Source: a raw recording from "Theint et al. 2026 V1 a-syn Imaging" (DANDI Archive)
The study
The authors inject primary visual cortex (V1) of Thy1-jRGECO1a mice with alpha-synuclein pre-formed fibrils, which seed aggregates, or a control solution, and image the awake mice through a cranial window over the following months, to test how this pathology affects spontaneous and visually evoked activity.

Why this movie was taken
It is one of many sessions; this one is mouse 899, 3 months after injection, with gratings. The file does not say which injection it got. Two-photon imaging of upper-layer V1; jRGECO1a brightens when neurons and their processes fire and does not report aggregates. Left: fluorescence. Right: rise above baseline (dF/F against each pixel's 30th percentile, 0 to +78%), same field; faint flickering grain is photon noise. By protocol, gratings in one of 8 directions were shown to the opposite eye for 1 s, then 3 s of gray; onsets and directions are not in the file. The clip is 59.6 s, raw frames 253-852 of 1500 (10 per s), 4 averaged per frame (0.4 s), so faster events are blurred. Pixels 1.1 µm. Rigidly aligned; motion in depth and bleaching uncorrected; contrast fixed; orientation may be rotated or mirrored.

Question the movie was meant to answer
Which neurons or processes change in fluorescence during grating viewing, when, and where in the field?

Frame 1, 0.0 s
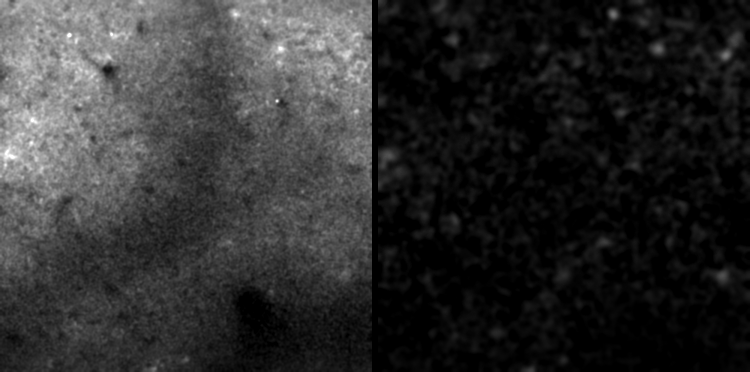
The tissue is a mat of dendrites, axons and cell bodies in upper-layer V1 of an awake mouse. In Thy1 lines the indicator is carried mainly by excitatory pyramidal neurons. When they spike, calcium enters through voltage-gated channels, binds jRGECO1a and brightens it within tens of milliseconds; in V1 of anaesthetised Thy1-jRGECO1a mice half of the signal is gone 0.11-0.18 s after the last response peak (PMC6181368), so most of a transient can clear between two of these 0.4 s frames. Gratings reach these cells through retina and thalamus, and in mouse V1 neurons preferring different directions are intermingled, so each grating should recruit a scattered subset. The study asks whether seeded alpha-synuclein alters that recruitment, but this mouse's injection is unknown, so one clip cannot answer it.

Diffuse neuropil dominates the resting fluorescence, and few cell bodies stand out. The broad dim bands are probably shadows of overlying surface vessels, and the small dark spots vessels in cross-section or unlabelled somata. The sparse bright puncta could be processes or indicator trapped in lysosomes, which is known for jRGECO1a (PMC4846379); resting brightness alone does not indicate firing.

The network is now near baseline. Only a few isolated spots, some about the size of a soma or smaller, rise weakly above the noise, consistent with sparse ongoing activity and no population-wide response. Whether a grating is on cannot be told.

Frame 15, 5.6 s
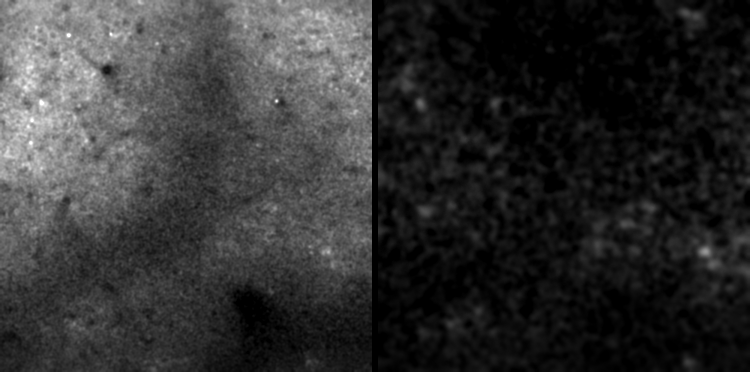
Single neurons fired first, then the network passed through a brief shared activation and returned to a quieter state. One cell near an edge was very bright at 0.4 s, and a rimmed soma lit alone at 1.6 s. At 2.0 s several scattered soma-sized spots brightened together, most strongly a pair near one edge of the field, while the neuropil rose more weakly over about half of it. The strongest member of the pair is cut by the field edge; at another edge an active cell shows a bright rim around a darker centre, as expected of a soma whose indicator is excluded from the nucleus.

By 2.4 s the neuropil was back at its floor, while the stronger edge cell stayed bright to 2.8 s and then faded, consistent with a short burst of spiking that lasted longer in one neuron. Common input to dispersed neurons and their processes probably drove the burst; a grating, spontaneous activity or arousal could each supply that.

Another soma fired at 3.2 s with little neuropil signal, and the field was nearly silent from 4.4 to 5.2 s, apart from one compact cell that lit at 5.2 s. That cell is now fading within a weakly raised patch of neuropil, so the active set has changed.

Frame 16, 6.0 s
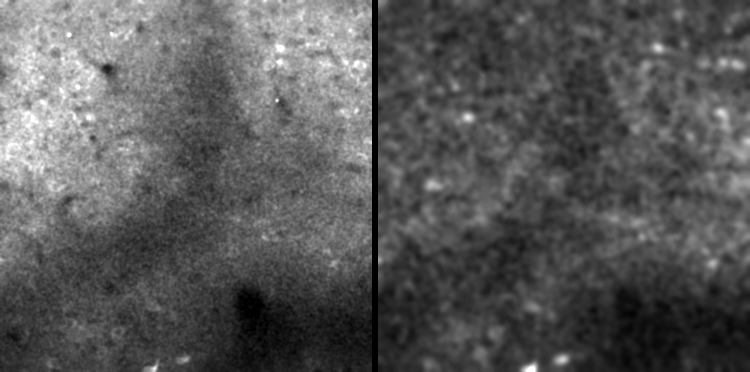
The network has jumped from quiet to a field-wide activation within one 0.4 s step. Neuropil brightens almost everywhere, least in the vessel-shadowed regions, while scattered soma-sized spots rise well above it. The strongest are a pair at one edge of the field, the same pair that led the burst at 2.0 s. Diffuse neuropil signal pools calcium from many dendrites and axons, so this breadth suggests shared input reaching most of the local circuit, with only some neurons driven to spike strongly.

The 4 s gap since the earlier burst matches the grating cycle, making a visual response more plausible, but two events cannot exclude spontaneous or arousal-driven activation. Unlabelled gaps and vessel profiles in the tissue look as they did before, so the rise is unlikely to come from movement in depth; the new bright spots are better read as active cells. The patch favoured at 5.6 s no longer stands out from the rest.

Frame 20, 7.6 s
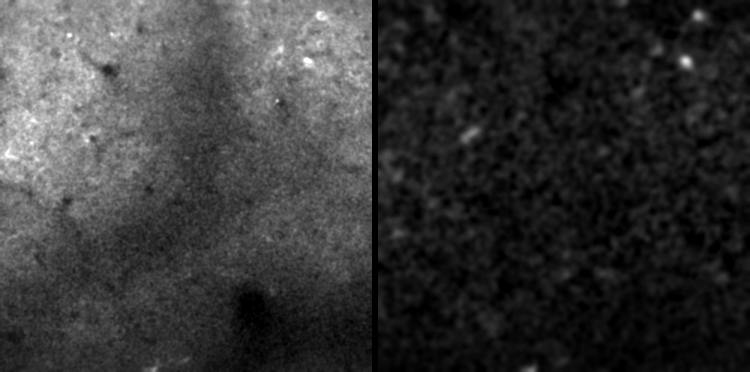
The shared activation came in two pulses and then subsided. Neuropil partly faded by 6.4 s and rose again at 6.8 s with a partly different set of soma-sized spots, including one very bright cell-sized disc. It fell steeply by 7.2 s and has now settled to a weak residual level rather than to silence. Neuropil was strongly raised for roughly 1.2 s, which would suit a 1 s grating, but spontaneous or arousal-driven bursts could look the same. The edge pair stayed bright longer: one member faded through 6.8 s, while the other held until 7.2 s and is now only a remnant.

The 6.8 s disc rose and vanished within single 0.4 s steps. That fits a brief burst of spikes, because jRGECO1a in Thy1 mice loses half its signal in less than 0.2 s (PMC6181368).

As the neuropil falls, two other soma-sized spots stand out, both rising from 7.2 s. They are probably late-firing neurons, either driven by the end of the input or active on their own.

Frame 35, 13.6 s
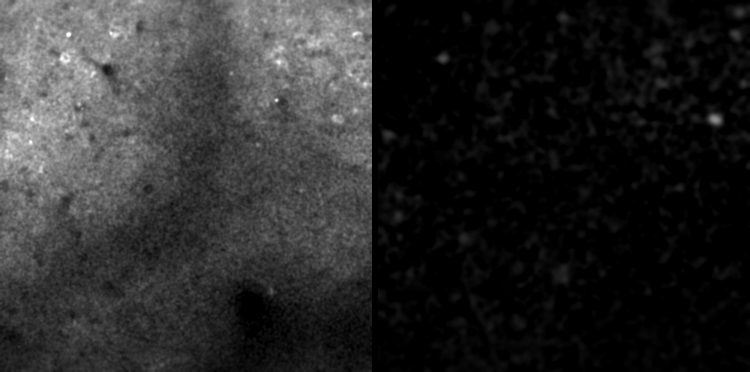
The local circuit fired together once more, a third shared activation 4 s after the last, then fell quiet. Beforehand, single cells fired while the neuropil was weakly raised: one peaked at 8.0 s, another at 8.8 s, and the second was still fading at 9.6 s as a corner cell lit. Neuropil rose across nearly all of the field at 10.0 s, decayed over about a second and was silent by 11.2 s. The repeated spacing strengthens the case for grating drive, although onsets remain unknown and arousal could contribute.

The leading neurons changed. The earlier edge pair joined again, but the stronger of its two members was much weaker than before. A corner cell was the brightest at 10.0 s, and a cell just inside the pair's edge became strongest at 10.4 s; it and a neighbour left a fading remnant at 11.6 s. A different grating direction could explain the new set.

One soma-sized spot then rises at 12.8 s, peaks at 13.2 s and is already fading now, while neuropil is near its floor. Its rise and decay in place suggest a neuron firing without strong local population activity.

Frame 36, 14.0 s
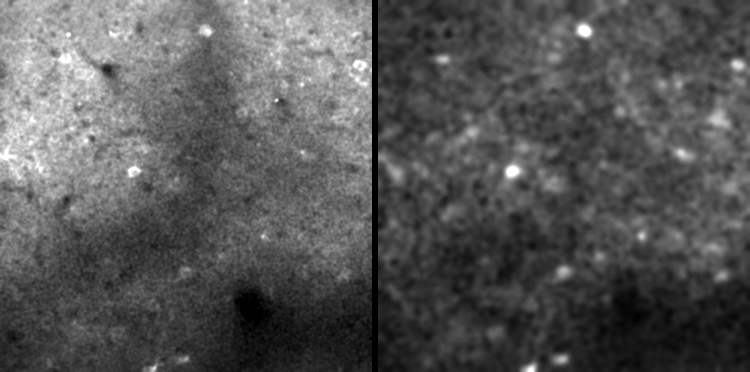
The local circuit fires together a fourth time, going from near silence to field-wide activation within one 0.4 s step. Shared bursts have now begun near 2, 6, 10 and 14 s, a rhythm that fits the 4 s grating cycle well and makes irregular spontaneous or arousal-driven bursts less likely as the main cause, though stimulus onsets are still unknown. Neuropil rises almost everywhere, least around the large dark vessel-like region.

Two widely separated neurons now lead: one lies in the vessel shadow, and the other shows a bright rim around a darker centre, as expected of a soma. Both stood far lower in the three earlier bursts, while the edge pair is active here as in all of them. So some cells answer every burst and others only this one, as expected if the bursts follow gratings of different direction and neurons differ in selectivity.

The cell that was fading at 13.6 s brightens again, now against raised neuropil that makes it look broader, so it probably fires with the circuit as well as alone.

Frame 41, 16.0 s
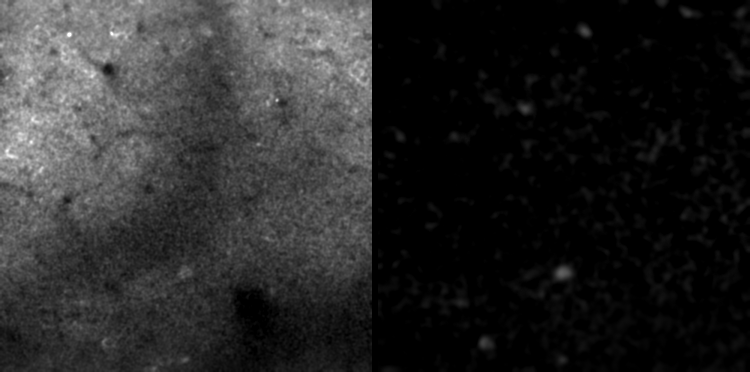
The local circuit sustained its fourth shared activation for about a second, then returned to near silence. Neuropil stayed at full height across most of the field through 14.8 s, fell clearly by 15.2 s and is now at its floor, a course that fits input from a 1 s grating followed by calcium clearance, although onsets remain unknown.

Recruitment was staggered. The two leading neurons held their peak through 14.8 s; the rimmed one then fell to about half by 15.2 s, while the one in the vessel shadow was still strong at 15.2 s and lost its excess by 16.0 s. Their stepwise decay in place supports real calcium transients. At 14.8 s an elongated, possibly two-cell spot and another at the field edge peaked, late in the burst, then faded as the neuropil fell.

A rimmed soma rose later still, at 15.2 to 15.6 s, and it and a moderately active cell now outlast the neuropil. Firing that continued past the shared input, or slower calcium clearance in those cells, could explain this.

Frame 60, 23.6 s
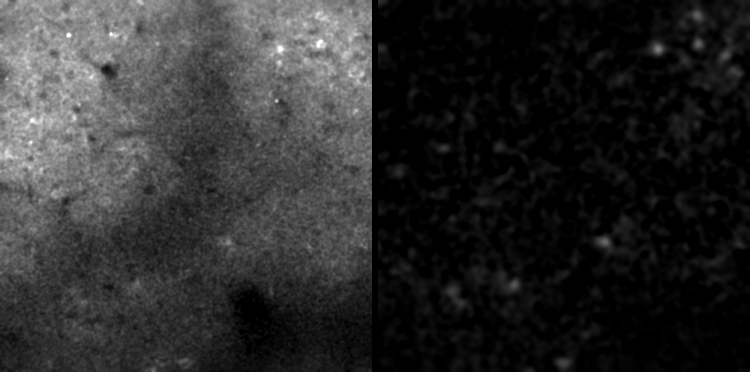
The local circuit goes through two further shared activations on the 4 s rhythm, both weaker than the one at 14 s. The first is modest, from about 18.0 to 18.4 s. The second begins at 22.0 s, dips and rises again at 22.8 s, when it covers about two thirds of the field. Signal is near its floor at 19.2 and 20.8 s. Neuropil was already slightly raised from 17.2 s, so arousal or spontaneous activity may add to any grating drive.

The active sets recall earlier bursts. The edge pair and a compact cell that lit at 2.0 s are bright again at 18.0 s, and the two-pulse course at 22 s resembles that at 6 s, each after 16 s, or four grating cycles. If directions follow a fixed order, the same orientation may be returning, but this is still a guess. At 22.0 s one other cell is by far the strongest and halves by 22.4 s, consistent with a short burst of spikes.

Other cells fire between bursts: two adjacent spots at another edge at 20.0 s, then one compact spot at 21.2 s. Neuropil is now near its floor, and a few weak spots remain, one of them also raised at 22.8 s.

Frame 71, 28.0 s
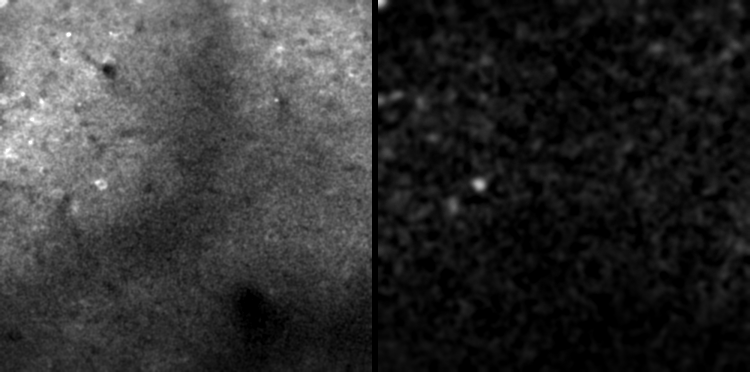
The local circuit goes through a seventh shared activation on the 4 s rhythm, and single neurons are now active while it rests. After near silence at 25.2 to 25.6 s, neuropil starts to rise at 26.0 s, spans about two thirds of the field by 26.4 s and is back at its floor by 27.2 s. The timing further favours grating drive.

The recruited neurons are again scattered, including cells on both sides of the large dark vessel-like region, which leave dimmer remnants in the same places at 27.2 s, as expected of calcium clearing after a burst. One of them is the cell that was strongest at 10.4 s. Its return after 16 s, four cycles, fits a neuron that prefers the orientation shown at both times. Before this, a weakly active cell peaked at 24.4 s while the neuropil was quiet, then faded in place, supporting independent firing.

At 28.0 s the neuropil is barely above its floor. A rimmed soma and a neighbour stand out, firing off the rhythm; the soma also fired alone at 3.2 s, so spontaneous activity is a likely source.

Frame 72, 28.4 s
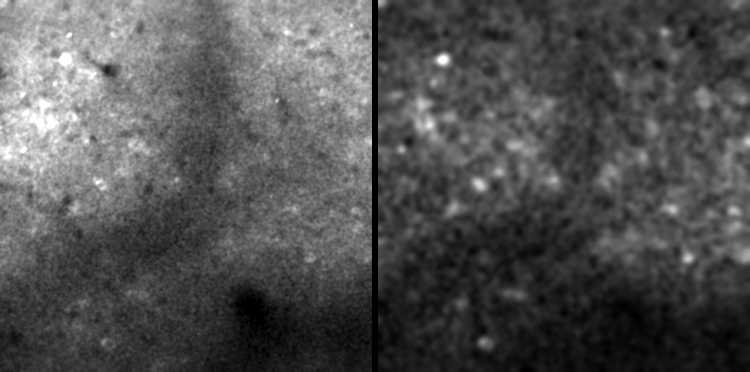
The local circuit goes from near silence to another shared activation within 0.4 s, this time about 2 s after the last one and so off the 4 s rhythm. Neuropil rises on both sides of the vessel shadow and least in the darkest region, which points to common input reaching many dendrites and axons at once. If the inferred cycle is right, this burst falls in the gray period and is probably spontaneous or arousal-driven. Not every shared activation here can then be assigned to a grating.

The recruited set supports that reading. The edge pair, which joined every on-rhythm burst so far, stays silent, as does the neuron in the vessel shadow that led at 14 s, although the neuropil is nearly as bright as then. Instead the rimmed soma, already active at 28.0 s, stays bright, and a compact disc, a cluster near one edge and scattered cells elsewhere rise. The disc marks a cell that was also active at 14.0 and 20.4 s, so it is a real neuron rather than one newly brought into focus. In other studies locomotion strengthens responses of V1 excitatory neurons during visual stimulation and less so in darkness (PMC5030095), but no behaviour is recorded here.

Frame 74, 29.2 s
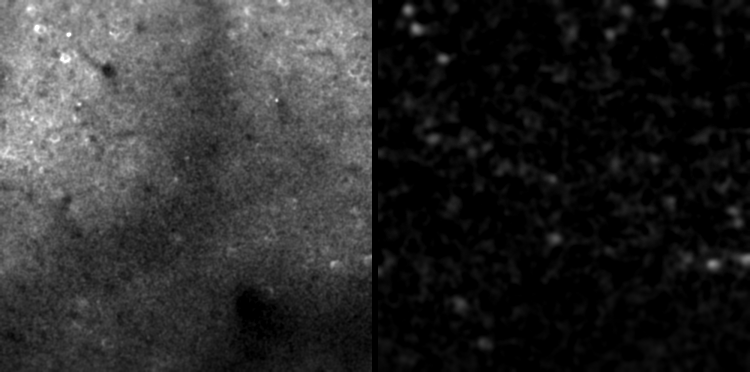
The off-rhythm shared activation was brief. Neuropil halved by 28.8 s and is now near its floor, so it was strongly raised for a single 0.4 s frame, against roughly 1.2 s for the 6 s burst. That suits a short spontaneous or arousal-linked input, with calcium clearing once spiking stopped.

Single neurons outlast it. The compact disc stays at full brightness at 28.8 s while the neuropil around it falls, then dims in place, which favours a real calcium transient. As it dims its rim becomes visible around a darker nucleus; at the peak the signal was too bright to show one. The rimmed soma and its neighbour also fade in place. Two soma-sized spots near the edge cluster peak at 28.8 s and fade, and two cells at another edge are now among the brightest. These are not the recurring edge pair, which has been silent throughout.

The branching vessel and other unlabelled profiles stay equally sharp, so the loss of signal is better explained by calcium clearance than by movement in depth.

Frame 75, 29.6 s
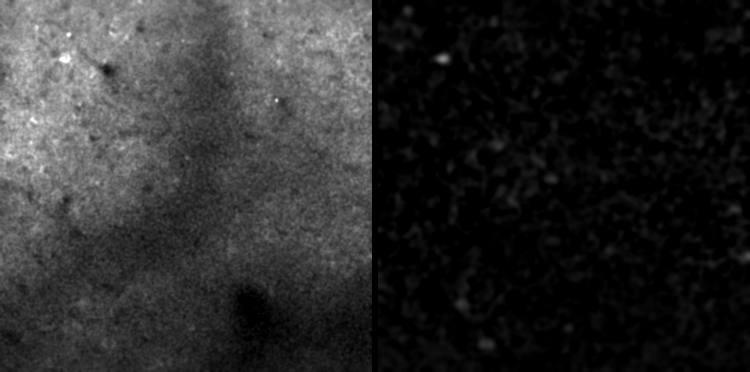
The local circuit has gone quiet again, with neuropil at its floor across the field and almost no neuron standing out. This fits calcium clearance after the brief off-rhythm activation. If the 4 s cycle holds, the next grating response is due at about 30 s, so this would be the end of the gray period.

The two edge cells that were bright at 29.2 s have lost most of their signal within 0.4 s. Such a loss needs no movement, since jRGECO1a in Thy1 mice falls by half in under 0.2 s (PMC6181368), and the fixed vessel profiles look as sharp as before. These cells had probably stopped firing by 29.2 s.

One soma-sized spot beside a small vessel-like profile, the disc of the off-rhythm burst, grows slightly stronger in place and is now the brightest. It probably fires on its own for a moment while the network rests.

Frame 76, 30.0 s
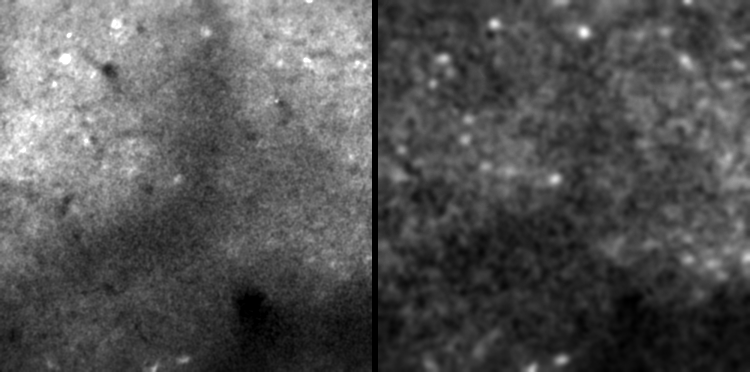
The local circuit goes from silence to field-wide activation within 0.4 s, at the time the 4 s rhythm predicted. That strengthens the case for grating drive more than another burst noticed afterwards would, and suggests that the off-rhythm burst near 28.4 s was added to the cycle rather than resetting it. Stimulus onsets remain unknown.

Neuropil rises on both sides of the vessel shadow and least around the large dark vessel-like region, as expected if most dendrites and axons share the input. Recruited cells are again scattered. The brightest lies in the vessel shadow and is one of the two neurons that led at 14 s, four cycles ago; the recurring edge pair, silent 1.6 s earlier, is active again; others are spread between. The return of both, after the off-rhythm burst passed them by, favours visual drive. One soma-sized spot near the field centre, also active at 28.4 s, brightens strongly in place. The cell beside the small vessel-like profile stays active but no longer leads.

The fine texture is blurred more than usual in this frame, so a small movement may smear some spots, but it cannot produce the field-wide rise.

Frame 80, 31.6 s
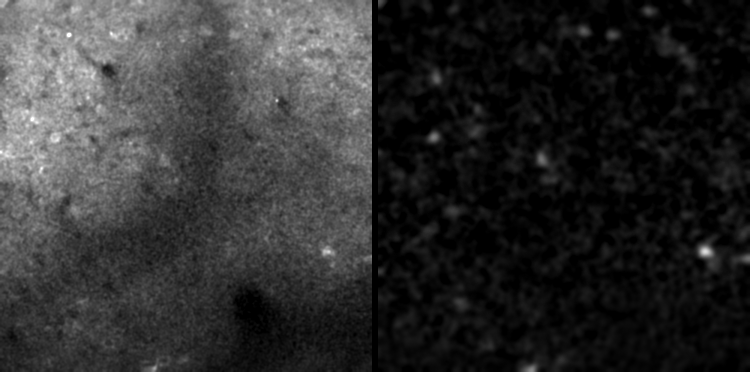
The local circuit held this on-rhythm activation for roughly a second, then fell silent. Neuropil stayed high at 30.4 s, had partly faded by 30.8 s, dropped steeply by 31.2 s and is now near its floor. That course resembles the 6 and 14 s bursts and outlasts the off-rhythm one, as expected if a 1 s grating sustained the input and calcium then cleared.

Individual neurons followed different courses. The cell in the vessel shadow was strongest at 30.4 to 30.8 s and then decayed in place, while the one near the field centre was already fading by 30.8 s. A close pair elsewhere peaked at 30.8 s, as it did late in the 14 s burst. The recurring edge pair also stayed bright until then, and one member still leaves a remnant. The set as a whole resembles that of 14 s, four cycles earlier, but the rimmed neuron that shared the lead then is much weaker now. Opposite directions of one orientation could give this mixture, driving orientation-selective cells both times and a direction-selective cell once.

A compact spot now lights up with the neuropil silent. It marks a cell that also fired between bursts at 5.2 and 8.8 s, so it is probably a spontaneously active neuron.

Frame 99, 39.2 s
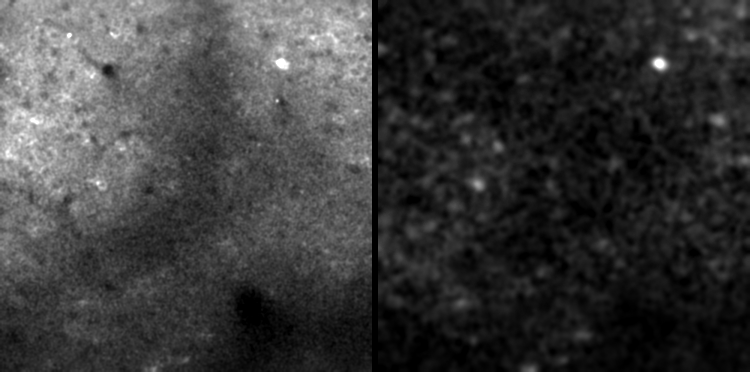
The local circuit falls fully silent and then goes through two more shared activations on the 4 s rhythm, one modest and one strong. Neuropil is at its floor at 33.2 and 33.6 s, moderately raised from 34.0 s and almost silent at 36.8 s. It is then strongly raised at 38.0 s, most in the tissue beside the large dark vessel-like region, where the earlier strong bursts were comparably bright; what differs is the weaker response elsewhere. It dips at 38.4 s and rises again at 38.8 s.

Each burst resembles one from the same place in an eight-trial cycle. At 34.0 s the edge pair and a compact cell light up as at 2.0 and 18.0 s. The two pulses at 38 s repeat those at 6 s, with a similar spread of active cells. Such recurrence favours repeated drive from the same grating direction or orientation.

The compact spot from 31.6 s peaks at 32.0 s and dims in place by 32.8 s, a real transient in a neuron firing without the population. As neuropil falls at 39.2 s, one soma becomes by far the brightest and probably fires strongly after the shared input; its filled look comes from a signal near the top of the display range.

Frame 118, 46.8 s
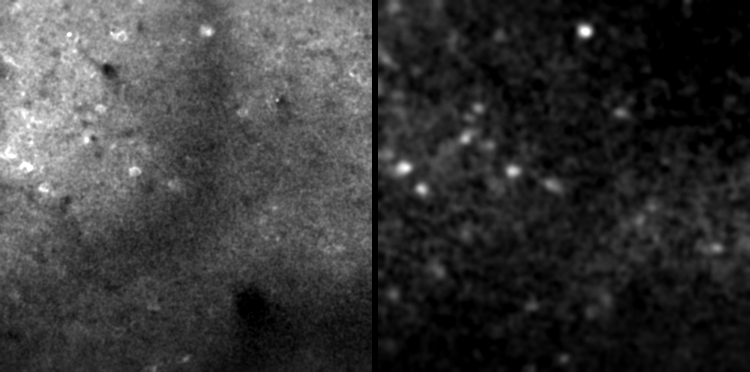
The local circuit goes through two more shared activations exactly on the 4 s rhythm, at 42.0 and 46.0 s. Neuropil is at its floor at 41.6 s and rises across three quarters of the field at 42.0 s, then fades over about a second to silence at 43.6 s. The active set resembles that of 10 s: the cell just inside the pair's edge, strongest then, is among the brightest at 42.4 s. The soma that dominated at 39.2 s had faded by 40.0 s, and two adjacent spots at or beside it light up in this burst. Single cells fire at 44.4 s, off the rhythm, and neuropil is weakly raised at 45.2 and 45.6 s.

At 46.0 s the whole field brightens within 0.4 s, as strongly as at 14 s, and the same two neurons lead: the one in the vessel shadow and the distant rimmed soma. Both stay near their peak at 46.4 s. This is 32 s after 14 s, or eight cycles, so the same direction has probably returned. The neuropil is now fading, unevenly, while both leaders and several cells near one edge remain bright, which suits staggered recruitment and calcium clearance.

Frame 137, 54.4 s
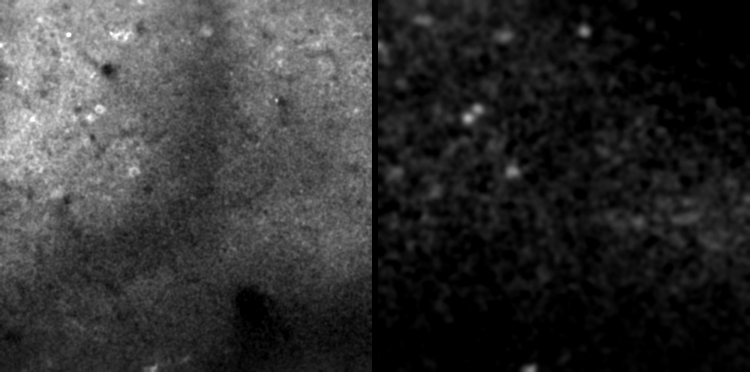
The local circuit falls quiet, responds again at 50 s, goes almost completely silent, then becomes modestly active. The 46 s activation is over by 47.2 s. A weak rise at 50.0 s is led by a compact cell; neuropil then covers about three quarters of the field at 50.8 and 51.2 s, later and weaker than in the strongest bursts. That compact cell, the edge pair and others were also active at 2, 18 and 34 s, so this again fits a recurring stimulus. At 51.2 s two cells near one edge fire strongly, one of them the disc of the 28.4 s off-rhythm burst.

From 52.0 to 52.8 s the tissue drops below its usual baseline. At 52.4 s a fixed bright punctum, presumably lysosomal, hardly dims while the tissue around it loses about a sixth of its signal, so pooled calcium has probably fallen rather than the light. Neuropil is weakly raised again by 53.2 s, before the predicted 54 s onset, and only a small response can be seen at 54.0 to 54.4 s.

Two touching neurons act partly independently. One fires at 48.0 and 48.8 s and again, very strongly, at 53.6 to 54.0 s with little neuropil signal; the other leads at 50.0 to 50.8 s. Both are raised at 54.4 s. Different stimulus preferences or spontaneous firing could explain this.

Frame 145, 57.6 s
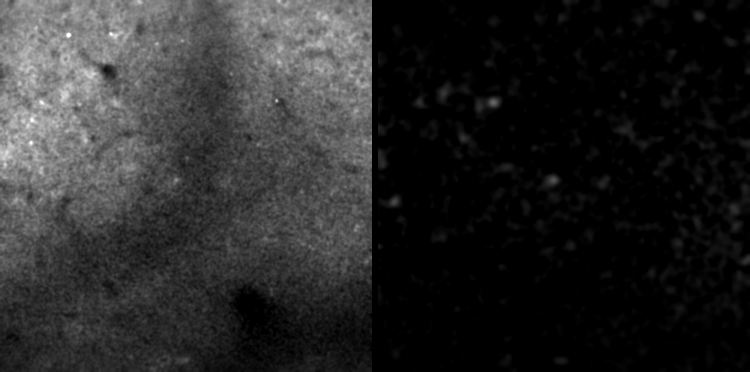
The local circuit lets its modest activation lapse, falls almost completely silent, then begins to stir again. Neuropil is already fading at 54.8 s and at its floor by 55.6 s, so any response to the grating predicted near 54 s was weak compared with the bursts at 6, 14 and 46 s. At 56.0 s the tissue is about 15% below its usual baseline, while a fixed bright punctum barely dims, so pooled calcium has probably fallen as it did near 52 s; less firing would explain it, though absorption by widening vessels could contribute.

Single neurons depart from this trend. The touching pair fades together, while a nearby soma, the rimmed neuron that led at 14 and 46 s, dims at 54.8 s, fires again at 55.2 s, stands alone as it fades at 55.6 s and is gone by 56.0 s. That course fits one short burst of spikes followed by clearance, without drive from the population. A rimmed soma lights up alone at 56.4 s. By 57.2 s a few weak spots appear, and two persist in place at 57.6 s with slight neuropil signal, before the predicted 58 s onset and therefore probably spontaneous or arousal-related.

